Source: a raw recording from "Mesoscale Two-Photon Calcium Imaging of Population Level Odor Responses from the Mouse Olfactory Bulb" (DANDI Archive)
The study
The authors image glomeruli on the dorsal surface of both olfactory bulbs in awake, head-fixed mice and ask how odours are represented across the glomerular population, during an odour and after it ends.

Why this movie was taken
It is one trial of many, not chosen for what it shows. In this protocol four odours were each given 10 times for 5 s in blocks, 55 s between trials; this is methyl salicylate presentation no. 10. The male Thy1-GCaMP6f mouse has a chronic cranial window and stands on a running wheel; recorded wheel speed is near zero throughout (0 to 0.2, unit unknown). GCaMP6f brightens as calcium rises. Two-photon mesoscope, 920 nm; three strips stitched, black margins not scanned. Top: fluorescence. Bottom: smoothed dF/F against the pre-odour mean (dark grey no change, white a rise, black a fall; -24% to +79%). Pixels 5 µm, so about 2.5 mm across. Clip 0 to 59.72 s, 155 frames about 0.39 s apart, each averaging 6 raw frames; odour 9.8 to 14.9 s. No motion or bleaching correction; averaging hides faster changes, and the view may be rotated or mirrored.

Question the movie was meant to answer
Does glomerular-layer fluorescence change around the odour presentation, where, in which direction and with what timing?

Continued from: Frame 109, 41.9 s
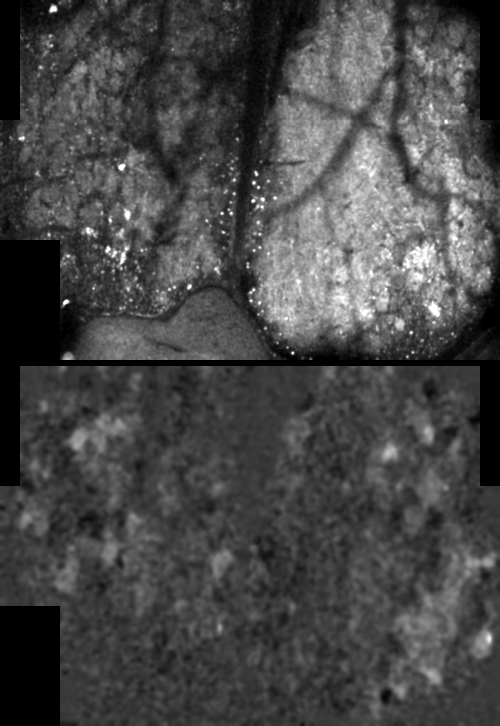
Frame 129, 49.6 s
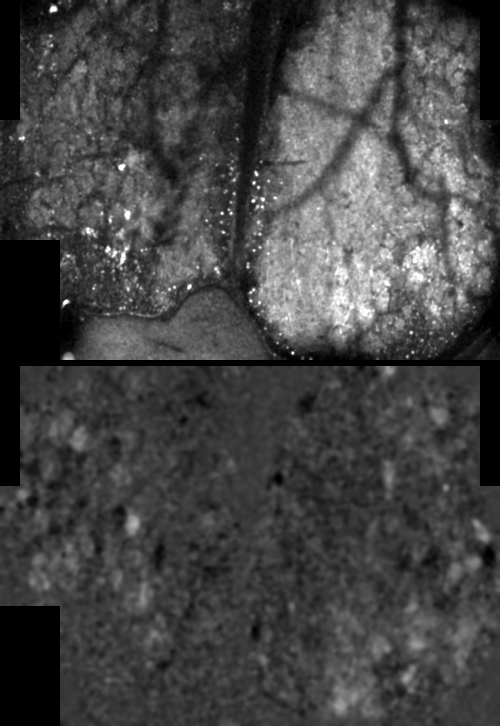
The lateral glomeruli of both bulbs fall into a trough within about a second of the last burst, ease partly around 45.8 s, then sink into one of their deepest troughs before rising together by 49.6 s, nearly 35 s after odour offset. Lows appear by 42.7 s and become concentrated in discrete glomeruli at 44.6 s. From about 48 to 49 s much of the brighter bulb's large lateral cluster goes dark, with matching groups in the dimmer bulb. Recovery over the next second is modest and gradual, more like renewed weak sniffing than a strong breath. It shows that the silence is reversible, not lasting suppression.

One glomerulus on the medial side of the brighter bulb's lateral field flashes abruptly at 46.5 s, is still bright at 46.9 s and is nearly gone by 47.3 s while its neighbours stay low. This is probably separate input, although a nearby vessel leaves movement possible. That bulb's posterior rise at 49.6 s extends medially beyond the usual cluster, so wider recruitment or a focal shift may contribute. The odour's pattern does not return.

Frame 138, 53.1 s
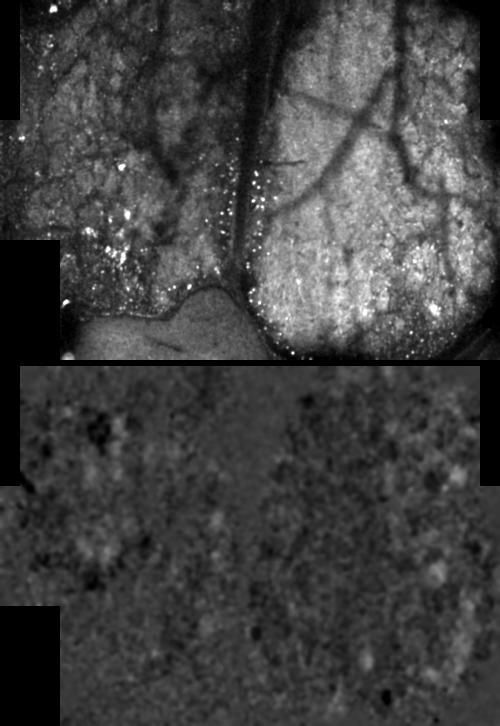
The lateral glomeruli of both bulbs sink into another deep trough and climb out by 53.1 s, 38 s after odour offset, with no shared burst in between. The rise at 49.6 s came up over two frames, never exceeded a few percent and faded by 50.8 s, so it was probably weak sniffing rather than the tail of a burst.

The descent is staggered. A few glomeruli go dark first, at 50.4 s, including one lateral in the brighter bulb and one anterior in the dimmer bulb; by 52.0 s the large lateral cluster and its counterparts across the midline have followed. Loss of weak inputs before strong ones would fit a waning sniff drive, with local inhibition possibly silencing the early ones. The tissue makes its largest shift of the trial at 52.3 s, about 1.5 µm sideways and probably also in focus, which may deepen the trough there.

Most lows clear by 52.7 s, but the dimmer bulb's anterior group stays dark. In the brighter bulb, a glomerulus bordering the first dark one is already raised at 52.0 s and stands out at 53.1 s, suggesting separate input. The odour's pattern does not return.

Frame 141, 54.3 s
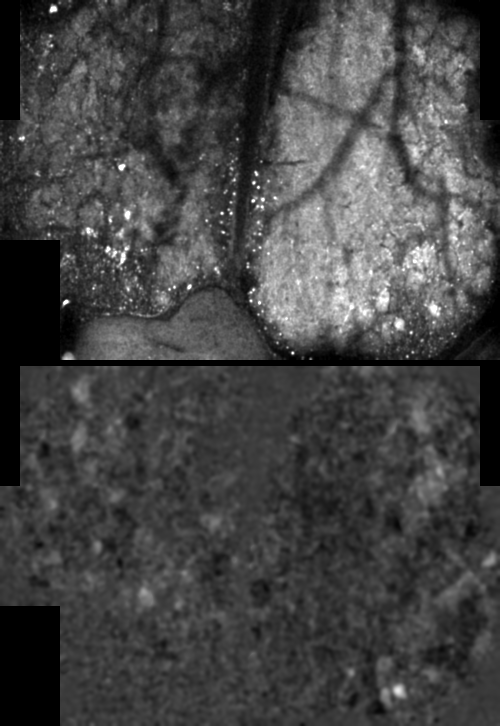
The lateral glomeruli of both bulbs fire another strong shared burst, nearly 39 s after methyl salicylate ended. Activity jumps from near the pre-odour mean to its peak by 53.5 s, remains substantial at 53.9 s and is mostly gone by 54.3 s. A strong breath or short sniff bout fits, with arousal as the alternative. The dimmer bulb's anterior group goes from darkest to among the brightest, so its lingering silence was again reversible.

Glomeruli differ in timing. The brighter bulb's posterior lateral cluster falls first, while an anterior lateral group holds or strengthens at 53.9 s and stays modestly raised. A small posterior glomerulus, dark during the peak, becomes the brightest as the burst ends and stands out in raw fluorescence. It is the same one that lit up late at 23.7 s and responded to methyl salicylate, so its lag recurs across bursts and suggests delayed input or release from lateral inhibition. Streaks along a lateral vessel show slight movement, which may contribute there and to the transient medial rim.

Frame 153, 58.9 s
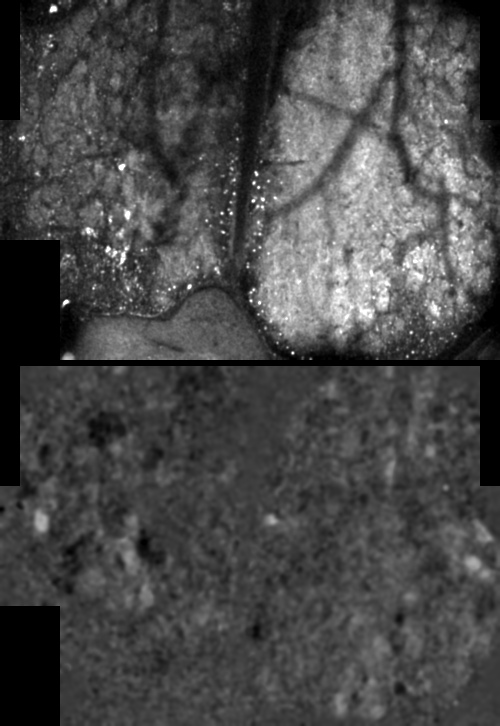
The lateral glomeruli of both bulbs fall silent right after the burst, stay low for about 3.5 s, then recover by 58.9 s, 44 s after odour offset. The trough is deep by 55.1 s, persists in much the same glomeruli through 57.4 s and eases by 58.2 s, with no burst interrupting it. Weak sniffing or low arousal could sustain it. Recovery is modest, with a far-lateral glomerulus in each bulb standing out; the dimmer bulb's anterior group, dark throughout, lags again, so it probably needs stronger drive.

Inside the brighter bulb's silent lateral cluster, a small glomerulus stays active, strongest with a neighbour at 56.6 s, and two anterior ones rise briefly. Separate input or escape from lateral inhibition could explain this. That bulb's interior lightens meanwhile, so a slight focal shift may contribute.

A small spot at the medial edge, about 50 µm from the centre of a glomerulus that answered the odour, climbs from 57.8 s, peaks at 58.5 s and is fading by 58.9 s. One spot does not amount to the odour's medial pattern returning.

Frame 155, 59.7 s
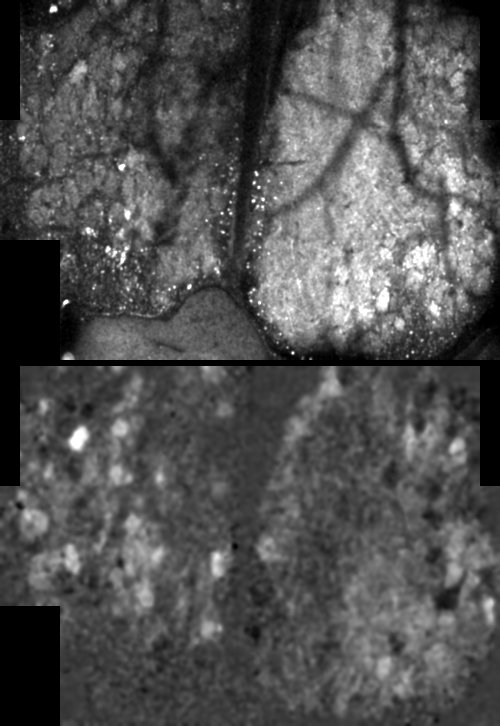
The lateral glomeruli of both bulbs end the trial with another strong shared burst, about 44 s after methyl salicylate ended. They jump from slightly above their pre-odour mean to a peak at 59.3 s and are only about half drained when the trial stops at 59.7 s. A strong breath or short sniff bout would produce this, with arousal the alternative. The dimmer bulb's anterior group again goes from dark to bright, confirming that its silence was reversible.

Decay is uneven. One anterior lateral glomerulus in the dimmer bulb stays the brightest, clear in raw fluorescence too, while a medial one strengthens as the population fades, suggesting later or longer input. In the brighter bulb, a lateral patch falls below its mean beside a vessel, so inhibition or slight movement could explain it.

Medial spots can therefore rise without odour, so what marked the methyl salicylate response was its sustained, sparse pattern during delivery. The late bursts recruit much the same glomeruli as those before odour and need no odour after-effect.

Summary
Sensory neurons carrying the same odorant receptor converge on shared glomeruli and excite mitral and tufted cells, while local interneurons shape that output. Thy1-GCaMP6f probably reports mainly the mitral and tufted tufts. Two activity patterns shared these bulbs. Lateral glomeruli on both sides alternated between brief bursts and troughs, bursting before odour (0.8, 3.1 and 7.0 s), in a cluster after it (15.9, 17.1, 19.4, 22.9 and 24.4 s) and more sparsely later (31.8, 36.8, 41.5, 53.5 and 59.3 s). None fell within the odour. Most bursts drained within about a second, and silent glomeruli later fired again, so their lows were reversible. Intermittent sniffing is the likeliest drive, since sniff bursts raise bulb-wide fluorescence in other awake mice even in clean air (PMC3610170); arousal is possible, and neither was shown. Methyl salicylate added a different pattern: about fifteen compact glomeruli, medial and lateral, rose from 10.1 s and mostly held through 14.7 s. Most medial ones collapsed soon after offset, while a few lateral ones stayed raised for about 5 s.

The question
Largely answered for the odour period. Fluorescence rises in a sparse set of glomeruli in both bulbs, roughly as many lateral as medial. An early group is up by 10.1 s, about 0.3 s after onset; a mainly lateral group joins about 0.8 s later. Most hold to 14.7 s. Location and persistence make this a convincing odour response. No decrease is clearly odour-driven: the glomeruli that look dark were already in their usual trough. After the odour, the early group loses more than half its signal by 15.1 s and is near baseline by about 16 to 17 s. At least one lateral responder in each bulb stays 20 to 25% up through the trough at 17.8 to 19.0 s and returns to baseline by 20.2 to 20.6 s, which looks like a real after-response. The broad bursts from 15.9 s resemble those before odour, so they need not be odour-driven, although five came within about 9 s of offset. In another trial of the same mouse and odour, the responding glomeruli also stayed partly raised for several seconds, but against a broad rise of the whole field. Sideways motion stayed below about 1.5 µm. One trial without breathing data cannot separate sniffing from lingering odour or sustained firing.

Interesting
1. The bursting glomeruli and the odour-driven glomeruli are largely different sets, even where both are lateral. Receptors of the bursting set may be more sensitive to airflow or background odour, or their glomeruli may receive more arousal-related feedback; other work links resting glomerular activity to airflow and to cholinergic input (PMC13116878). I am confident of the pattern and moderately so of sniffing. Record respiration and pupil size, deliver clean air, and block one nostril: airflow drive should weaken on that side.

2. A posterior glomerulus in the brighter bulb fires late in several bursts: low or near its mean at the peak, bright as the population fades (19.8, 23.7 and 53.9 to 54.3 s). It also responds to methyl salicylate. Delayed input or release from lateral inhibition could explain this; moderate confidence, because sideways movement was too small. Use faster imaging and silence short-axon or periglomerular cells.

3. One anterior lateral glomerulus in the dimmer bulb repeatedly outlasts bursts (16.3, 23.7 and 59.7 s), yet goes dark in troughs. Stronger or later input, or slower local decay, could do this; moderate confidence. Compare receptor-terminal and mitral/tufted calcium there across trials.

